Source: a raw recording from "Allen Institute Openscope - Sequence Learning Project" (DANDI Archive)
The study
Head-fixed mice on a running wheel passively watch three 2 s natural movie clips (A, B, C: greyscale close-ups of mice and their surroundings) while a multi-plane two-photon microscope images four visual cortical areas at two depths each. Sessions in random order come before and after training in the fixed order A-B-C. The study asks whether cortical neurons come to predict a learned sequence, and whether several areas do so.

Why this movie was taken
It is one of many recordings, not chosen for what it shows. It covers repeats 4-14 of 500 at the start of a training session, with no earlier training on record. Awake female mouse 677038 (102 days; Cux2-CreERT2;Camk2a-tTA;Ai93) expresses GCaMP6f in upper-layer excitatory neurons, which brighten when they fire. One plane in posteromedial visual cortex (PM), 169 µm deep. Left: fluorescence, fixed contrast. Right: dF/F against each pixel's median in this clip, 0% black to +50% white; flickering speckle is noise. 142 frames over 59.25 s, about 0.42 s apart, each averaging 4 raw frames; motion-corrected, cropped, shrunk and smoothed; 1.19 µm per pixel. Clips run back to back: C at 0.8 s, A at 2.8 s, B at 4.8 s, then every 2 s. The mouse runs throughout (3 s means 39-61 cm/s).

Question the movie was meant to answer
Which cells, if any, change in fluorescence, when, and is there any relation to the clips?

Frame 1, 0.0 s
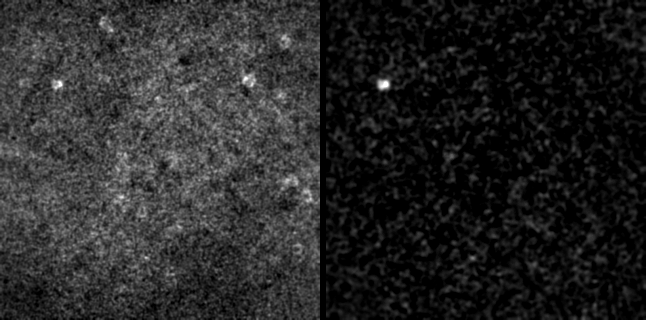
This is a patch of layer 2/3 in posteromedial visual cortex (PM), a higher visual area that receives input from primary visual cortex and, in other work, also carries running and arousal signals. Its excitatory neurons make GCaMP6f: spikes open voltage-gated calcium channels, calcium binds the sensor, and the soma brightens within about 0.1 s and then fades over several hundred milliseconds. Single spikes may be missed here, so bursts should dominate. The mouse has no recorded training yet, so the recording probes how PM responds to A-B-C early in exposure, before a learned prediction would be expected.

At this moment, about 1.2 s into a B clip, PM is sparsely active. One neuron stands well above its own median in dF/F, so it has probably just fired a burst, though its onset preceded the movie and one frame cannot tie it to B. Several other somata, some ring-shaped because the sensor is largely kept out of the nucleus, are visible in raw fluorescence but dark in dF/F; their brightness is baseline, reflecting resting calcium, sensor level or focus. The diffuse haze is probably neuropil, and the small dark gaps are probably vessels or unlabelled cells. The mouse is running, so locomotor drive is another possible influence.

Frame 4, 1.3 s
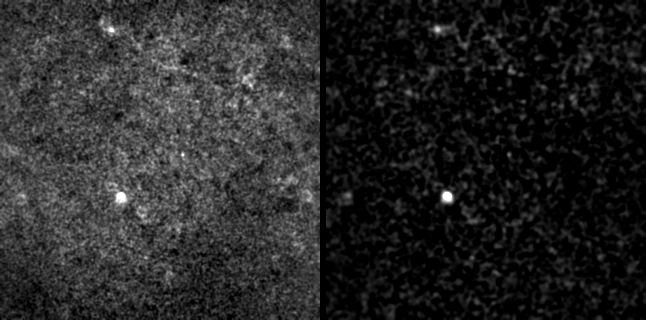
Activity in PM passes from one neuron to others around the change from B to C. The neuron already active at the start brightens further at 0.4 s, so it probably kept spiking late in B, then drops to less than half that level by 0.8 s and is near its median by 1.3 s. At 0.8 s two adjacent somata, both near baseline before, approach the dF/F ceiling together. One is back near its resting ring by 1.3 s, suggesting a brief burst; its neighbour stays bright, from either longer firing or a larger calcium load. A faint thread above the pair at 0.8 s may be a calcium-filled dendrite.

The timing suits a response to C's onset, and shared input could drive both cells, but each frame averages about 0.4 s, so late B, running or chance remain possible. Recurrence near 6.8 s, when C returns, would be the test. At 1.3 s a compact spot beside a resting soma rises, and a faint thin process leading away from it rises too, so this is probably dendritic calcium rather than another cell body firing. Most labelled cells stay quiet.

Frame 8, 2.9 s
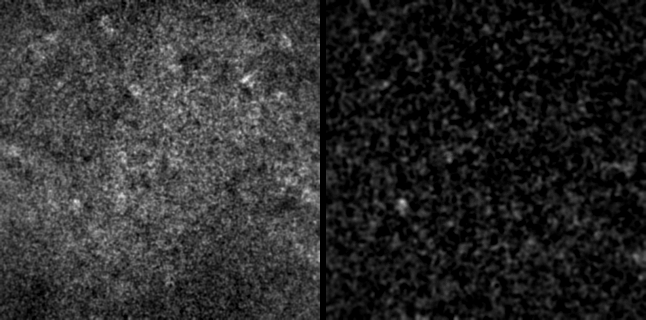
PM keeps handing activity from one neuron to the next as C plays, with each transient short. The cell left bright from the earlier pair falls by about a third by 1.7 s and is only weakly raised by 2.1 s. Meanwhile another soma, near baseline at 1.3 s, reaches the dF/F ceiling at 1.7 and 2.1 s, is down by about a third at 2.5 s and is only faintly raised at 2.9 s. That is probably one strong burst, followed by calcium clearance and unbinding from the sensor. The compact, probably dendritic spot peaks at 1.7 s and has faded by 2.1 s.

The soma's burst began about 0.5–0.9 s into C, too late for a simple onset response. It could follow a feature later in the clip; a repeat near 7.7 s would support that, while running or spontaneous firing remain alternatives. A cell at the field's edge peaks at 2.1–2.5 s, and two others rise moderately.

As A begins, around 2.9 s, only one faint rise, already starting at 2.5 s, stands out. The whole background brightens in that frame and veils the somata, but the cells stay in focus, so the quiet is probably real.

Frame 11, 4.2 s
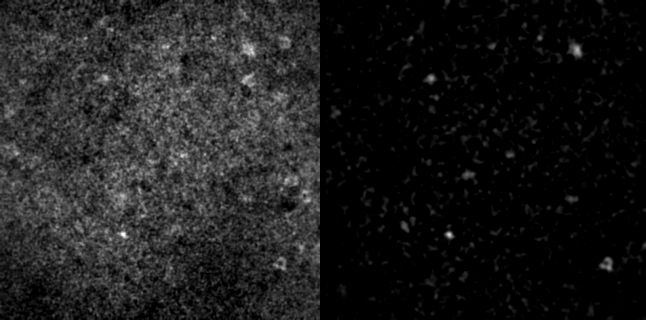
PM goes nearly silent early in A, then a small group of neurons fires midway through the clip. At 3.4 s almost no cell rises above its median although resting somata are clearly visible, so the lull is a real pause in strong firing.

At 3.8 s, about 1 s into A, one cell brightens strongly and two others moderately. By 4.2 s the strong one has lost half its signal and the other two have faded, which fits brief bursts. A second set replaces them: two somata, only faintly raised at 3.8 s, become brighter, one with a clear dark nucleus, and a compact spot appears, possibly the edge of a soma or a dendrite.

This clustering could follow features within A, too late for a simple onset response. Recurrence near 9.8–10.2 s would support that; shared arousal, running or spontaneous firing could also recruit several cells.

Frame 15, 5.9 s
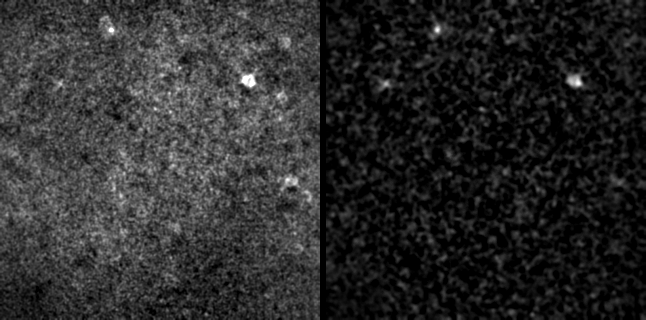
PM's midway-A group mostly fades by 4.6 s, and around the change to B (4.8 s) activity moves into other cells and, more visibly than before, into dendrites. At 5.0 s a thin forked process lights up across the upper field, together with the compact spot beside a resting soma, which is close to the dF/F ceiling at 5.0 and 5.5 s. The same spot and a faint stretch of process rose early in C, at 1.3 s, so they probably belong to one neuron whose dendrites fill with calcium, from back-propagating spikes or a local dendritic event; its parent soma is not identified. The process is still faintly visible at 5.5 s. The spot was already faintly raised at 4.6 s, so B's onset may not have triggered it.

A ring-shaped soma brightens at 5.0 s and fades by 5.5 s, when two others rise together. One is nearly gone at 5.9 s, the other stays strong, suggesting continued firing, and the neuron that was active at the very start begins to rise again.

The whole background also brightens from 5.0 s. It gains about the same amount in bright and dark tissue while the field barely moves, so stray light from the stimulus screen is more likely than neuropil firing or brain movement.

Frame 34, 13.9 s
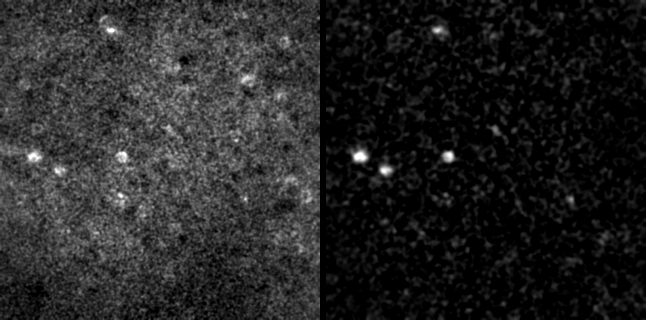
PM is now repeating itself with the 6 s sequence: cells fire again at the same points in the clips, as expected if features in each clip drive them. The neuron active at the movie's start, in late B, fires again at 6.3 s and 12.2 s, about 1.4 s into B each time. The neuron bright at 5.9 s, about 1.1 s into B, brightens again at 11.8 s. Another soma, which burst 0.9 s into C at 1.7 s, is lit at 7.6–8.0 s and again at 13.4–13.9 s. Its neighbour is weakly raised at 8.0 s and strong at 13.9 s, while a third, nearer the field's edge, is bright only the second time, so responses vary.

A's lull recurs at 8.8–9.2 s, and the mid-clip cells of 4.2 s fire together again, more strongly, at 10.1 s. Near B's onset at 10.9 s the spot and its thin process refill, with a ring-shaped soma that was only weakly raised at 5.0 s. They refill again at 13.4 s, 0.6 s into C, so this neuron follows two clips.

The adjacent pair of 0.8 s stays silent when C returns at 6.8 s but fires again at 12.6–13.0 s: one cell leads in late B and the other follows at C's onset, so they are probably driven separately. Continuous running alone explains this timing poorly. Stimulus drive suffices; nothing here demonstrates learned prediction.

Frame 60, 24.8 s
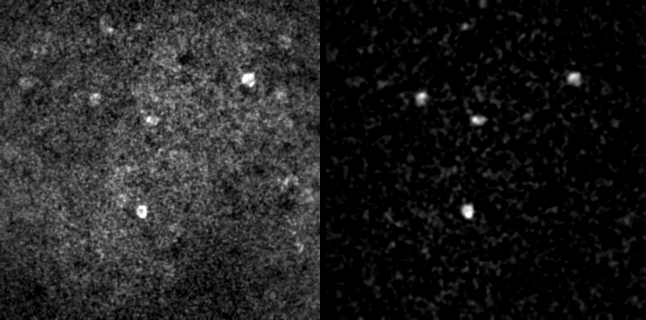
PM now has two highly reliable responses, one in late B and one in C. The soma that fired 1.1 s into C at 13.9 s is at the dF/F ceiling at 19.8 and 20.2 s, suggesting a longer burst or two close together. Its partner is only weakly raised by 20.2 s and the cell nearer the edge shows no clear rise. The late-B neuron is strong again at 18.1–18.5 s and 24.4 s, about 1.3–1.6 s into B. Clip content therefore fixes when these cells tend to fire, while trial-to-trial excitability probably sets how strongly.

The dendritic spot gives its longest event here: it is raised at 16.4 s, before B begins, fills with branches on both sides at 16.8–17.2 s, and stays bright to 18.5 s. At 19.3 s, in C, the spot brightens again with almost no process; at 23.1 s, early in B, both refill.

Mid-A responses vary. At 15.5–16.0 s one cell of the 3.8 s group fires strongly while the 10.1 s group stays silent. After the early-A lull at 21.0 s, that group rises only weakly at 21.9–22.3 s.

Around C's onset at 24.8 s four cells are bright. Two of them were already raised at 24.4 s, so late-B drive, not prediction of C, may explain part of this.

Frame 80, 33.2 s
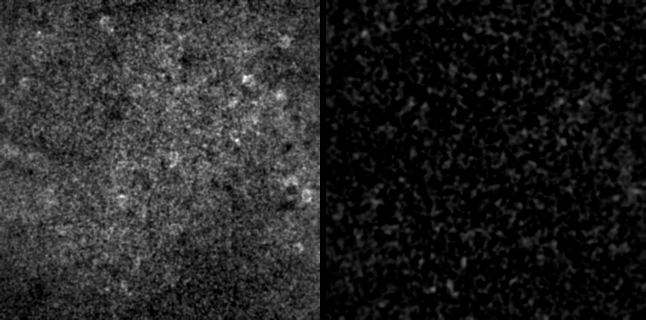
PM goes through another full A-B-C cycle with the same sparse sequence. The C cell fires at 25.6–26.0 s and again at 31.5–31.9 s, reaching the dF/F ceiling about 1 s into C, then falls by about two-fifths by 32.4 s and to near baseline in the next frame. After its first burst it stays weakly raised until 27.3 s, early in A, so some firing probably outlasts C.

At 28.2 s, 1.3 s into A, the mid-A neuron of 10.1 s fires strongly. In B, at 30.3 s, the late-B neuron fires on time with a central soma, also active in late B at 12.2 s, and a weaker third; short extensions from the central one may be proximal dendrites. The adjacent pair then repeats its order, one cell at 30.6 s in late B and its neighbour at 31.1 s, just after C's onset.

The dendritic spot is silent early in this B but moderately bright at 31.1–31.5 s in C, so its B response can fail. The background rises with B again; its even spread across bright and dark tissue makes stray screen light likelier than neuropil firing.

At 33.2 s, early in A, PM is silent again.

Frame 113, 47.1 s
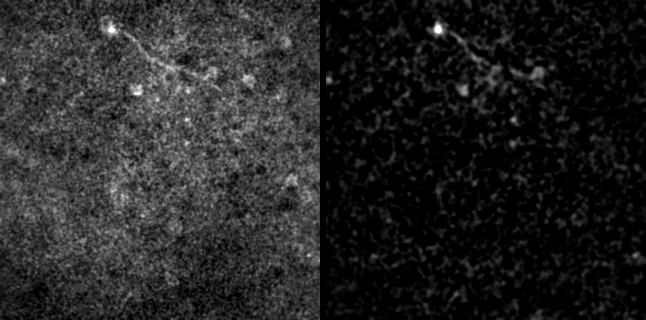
PM keeps its clip-locked rhythm over this stretch, and B at 34.8 s recruits it unusually strongly. The dendritic spot and its branches refill by 35.3 s, and the soma beside the spot, quiet in its earlier events, fires hard with them. That soma is thus probably a separate cell with its own burst. At 35.7 s the cell that fired late in earlier B clips saturates so strongly that several proximal dendrites stand out around it. The late-B neuron follows at 36.1 s, the C-onset cell at 36.9 s and the C cell at 37.8 s.

The spot and process light together again at 43.3 s, 0.5 s into C, and at 47.1 s, 0.3 s into B, but are quiet at 41.2 s, early in the preceding B. Spot and process therefore behave as one neuron that favours early B and early C without being obliged to fire in either. By 44.1 s only the spot remains, perhaps because thin dendrites clear calcium faster.

A soma below the process rises at 34.9, 41.2 and 47.1 s, early in B, but also at 45.4 s in A, so its preference is not exclusive. Near C's onset, at 42.9 s, the adjacent pair fires briefly together, and the C cell follows more weakly than usual at 43.7 s. A's lull returns at 45.0 s. Variable spiking around stimulus-driven timing explains this without prediction.

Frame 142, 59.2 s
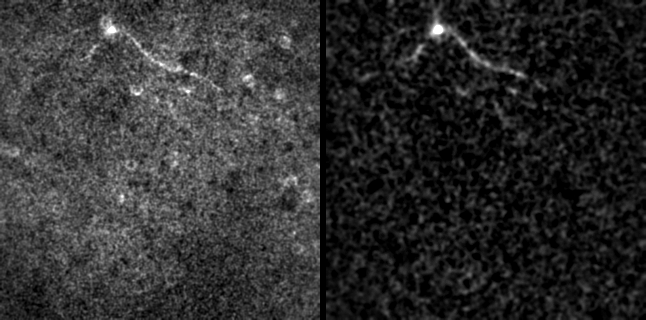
PM ends the minute with its dendritic event returning at B. At 58.8 s, as B begins, the spot brightens and its long process refills with calcium, after both were quiet at 58.4 s; by 59.2 s the process is stronger and a shorter branch on the other side is clear, as at 16.8 and 35.3 s. Several branches converging on the spot suggest an ascending dendrite at a branch point, its parent cell perhaps deeper. Shared activation fits back-propagating spikes, although a dendritic calcium event remains possible. The preceding B also evoked it, but only briefly: the spot and a faint process lit at 52.9 s and were near baseline by 53.4 s, so the response varies in length as well as in occurrence.

The late-B neuron fires at 48.3 and, strongly, at 54.2 s. At 54.6 s, still in late B, one of the adjacent pair fires hard and is near baseline by 55.5 s; a soma quiet until now fires once at 55.0 s. The C cell reaches the dF/F ceiling at 50.0 and 55.8 s, about 1 s into C. A's early lull returns at 57.1 s, then the mid-A neuron, strong at 52.1 s, fires again at 58.0 s. Across the minute, variable, stimulus-driven responses suffice; prediction would require comparing altered clip orders.

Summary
PM's layer 2/3 excitatory neurons are mostly quiet, with small, changing sets firing brief bursts that GCaMP6f reports as somatic brightenings usually lasting one to three frames. Feedforward input carrying clip features probably sets their timing, while trial-to-trial excitability affects strength. Two neurons respond in every repeat. One brightens 1.3–1.6 s into all ten B clips seen to that point (0.4, 6.3, 12.2, 18.1, 24.4, 30.3, 36.1, 42.4, 48.3 and 54.2 s). The kymograph's central soma brightens in all ten C clips, first clearly 0.6–1.0 s after onset, with occasional rises in B (5.5 and 16.8 s). Between them, one cell fires at the change from B to C in eight of ten repeats, and its neighbour within about 0.3 s of C's onset in five (0.8, 13.0, 31.1, 37.0 and 42.8 s). Early A is repeatedly quiet: in its first second about one structure is active per frame, against nearly three otherwise. A mid-A neuron follows at 1.0–1.4 s in seven of ten A clips. A branching, probably dendritic structure fills with calcium around B's onset in eight of ten B clips and early in C in about half.

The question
Mostly answered. A small minority of labelled cells change clearly, and about a dozen recur at a fixed point in the clips, most reliably the late-B and C cells. Other cells fire once or too irregularly to assign. The background also brightens and dims with the clips, most at B and early C. It does so almost equally in bright and dark tissue, and a later session of the same mouse, standing still, shows the same time course. This is probably stray screen light rather than neuropil, running or movement; the cells' transients stand well above it. Because order is fixed, the movie cannot separate a response to one clip from a delayed response to the clip before or to sequence position, and it does not show prediction. Continuous running alone explains the 6 s recurrence poorly.

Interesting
First, four cells divide the passage from B to C: late B, the change itself, C's onset, and 0.6–1.0 s into C, with reliabilities from five to ten in ten. PM neurons may tile a clip with different latencies. I am confident of the timing in these cells, but not of the claim for the population. Faster imaging, all 500 repeats and shuffled order would test it.

Second, the dendritic spot and its branches light together in many events, including 5.0, 13.4, 16.8, 35.3, 43.3, 47.1 and 59.2 s, but at 19.3 s the spot brightens almost alone and at 13.9 and 44.1 s it outlasts them. Stronger bursts may carry calcium further into branches, or thin branches may clear it sooner. That they belong to one neuron is likely; the mechanism is a guess. The soma beside the spot is probably not the parent, since it fires with it clearly only at 34.9–35.7 s. Volume imaging or simultaneous electrophysiology would help.

Third, the early-A lull could reflect few effective features, inhibition after C, or adaptation. Its recurrence is secure, its cause unknown. Presenting A after other clips or grey, while imaging interneurons, would separate these.

